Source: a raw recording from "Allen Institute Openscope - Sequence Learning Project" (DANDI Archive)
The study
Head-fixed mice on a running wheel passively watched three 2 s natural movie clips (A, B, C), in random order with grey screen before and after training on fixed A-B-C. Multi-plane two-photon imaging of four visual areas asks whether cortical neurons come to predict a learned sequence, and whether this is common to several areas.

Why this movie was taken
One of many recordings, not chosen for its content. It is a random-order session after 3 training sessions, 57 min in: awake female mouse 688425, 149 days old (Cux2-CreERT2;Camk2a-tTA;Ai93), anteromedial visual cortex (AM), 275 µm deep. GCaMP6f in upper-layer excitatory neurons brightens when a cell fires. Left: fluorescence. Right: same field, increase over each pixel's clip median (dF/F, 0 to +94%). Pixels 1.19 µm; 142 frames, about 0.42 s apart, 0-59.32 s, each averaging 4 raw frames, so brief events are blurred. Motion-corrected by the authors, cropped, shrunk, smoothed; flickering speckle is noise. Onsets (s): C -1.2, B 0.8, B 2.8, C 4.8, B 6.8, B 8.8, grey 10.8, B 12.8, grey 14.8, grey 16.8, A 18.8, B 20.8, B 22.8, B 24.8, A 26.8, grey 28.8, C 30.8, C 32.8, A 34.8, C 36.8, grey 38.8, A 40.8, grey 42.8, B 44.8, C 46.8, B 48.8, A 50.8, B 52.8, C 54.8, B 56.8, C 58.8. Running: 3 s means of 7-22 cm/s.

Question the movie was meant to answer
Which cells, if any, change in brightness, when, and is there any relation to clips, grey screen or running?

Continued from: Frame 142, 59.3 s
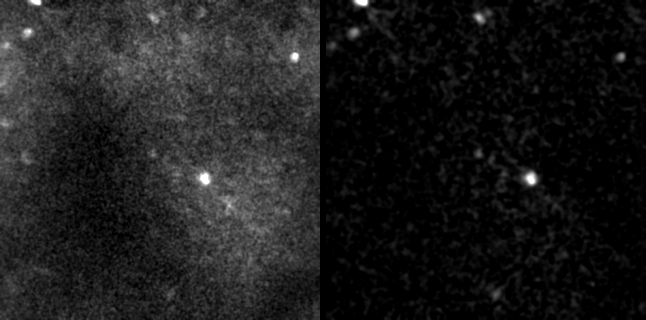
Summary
Excitatory neurons in AM fire in sparse, brief bursts. Calcium entering with spikes brightens GCaMP6f, and pumping it out dims each cell over about a second. The field was silent at 0.0 s, then activity passed among small groups of cells, some of which came back to the same stimulus. Grey screen did not quiet them: about twice as much of the field was bright under grey as during clips. An upper soma started within 0.7 s of the onset of all five grey periods (11.4, 15.1, 29.4, 39.5 weakly, 43.3 s) and never started during a clip. A soma beyond the dim zone lit in all five at less regular delays. The soma beside the curved process, with the process and patch, often joined them, and in the last two grey periods that soma led its neighbour. During clips, other cells recurred at fixed points: one in C, one late in B, and more weakly or rarely in A. One edge soma fired strongly at 1.7, 9.7, 19.4, 21.5, 31.1, 33.2 and 57.6 s, in A, B and C alike. Visual input, a state or offset signal under grey, and recurrent drive probably all contribute.

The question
Partly answered. Many cells clearly change brightness, and several prefer one stimulus, though none answers every presentation. One soma rose 0.7-1.1 s into four consecutive Cs (31.5, 33.7, 37.9, 47.5 s), missed two others and fired in nothing else. One rose late in six of twelve Bs (10.1, 13.9, 22.3, 24.0, 26.1, 50.5 s) and in nothing else. A small soma rose late in four of six full Cs. When stimulus labels were shuffled, about 1 of 99 active sites passed the same test by chance and at most 3 in 95% of shuffles; 13 passed with the true labels. The sites include parts of the patch, so they are not all separate neurons. The same test on this mouse's posteromedial area found many more, including a cell that answered all seven full Cs, so the method can detect strong locking. Running is not resolved: the mouse ran throughout, and 3 s speed showed no clear relation to activity (rank correlation -0.43, matched or exceeded by 26% of time-shifted controls). One minute cannot test learned prediction.

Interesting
1. The grey-active cells could signal clip offset, release from suppression by the clips, or the absence of an expected clip. In trained mouse V1 layer 2/3, activity rose when an expected stimulus was omitted, but substitutions drove no significant error response (PMC10849505). The upper soma stayed active across grey-to-grey at 16.8 s, so it is not purely a brief offset cell. Moderate confidence in the grey link, low in the cause. Test: compare these cells before and after training, by the clip before grey, and with running as a covariate.

2. The two-process neuron fired strongly 0.5 s into both B-to-A switches (27.3, 51.3 s), weakly (about 20%) in the A after grey at 18.8 s and hardly in the other two. A preference boosted by a preceding B, or surprise if training made C expected after B, would fit. In the first switch it was already rising 0.1 s into A. Low confidence. Test: compare all As by preceding clip, before and after training.

3. The curved process and patch repeatedly lit together, with a bright core at 44.6 s, suggesting one slightly out-of-focus neuron. However, the patch was strong at 18.9 s with the process only faint, and a compact soma at its edge fired at 21.0 s as the patch faded, so there are probably at least two sources. Moderate confidence that process and patch are related, low that they are one cell. Test: a z-stack, sparse labelling and faster imaging.

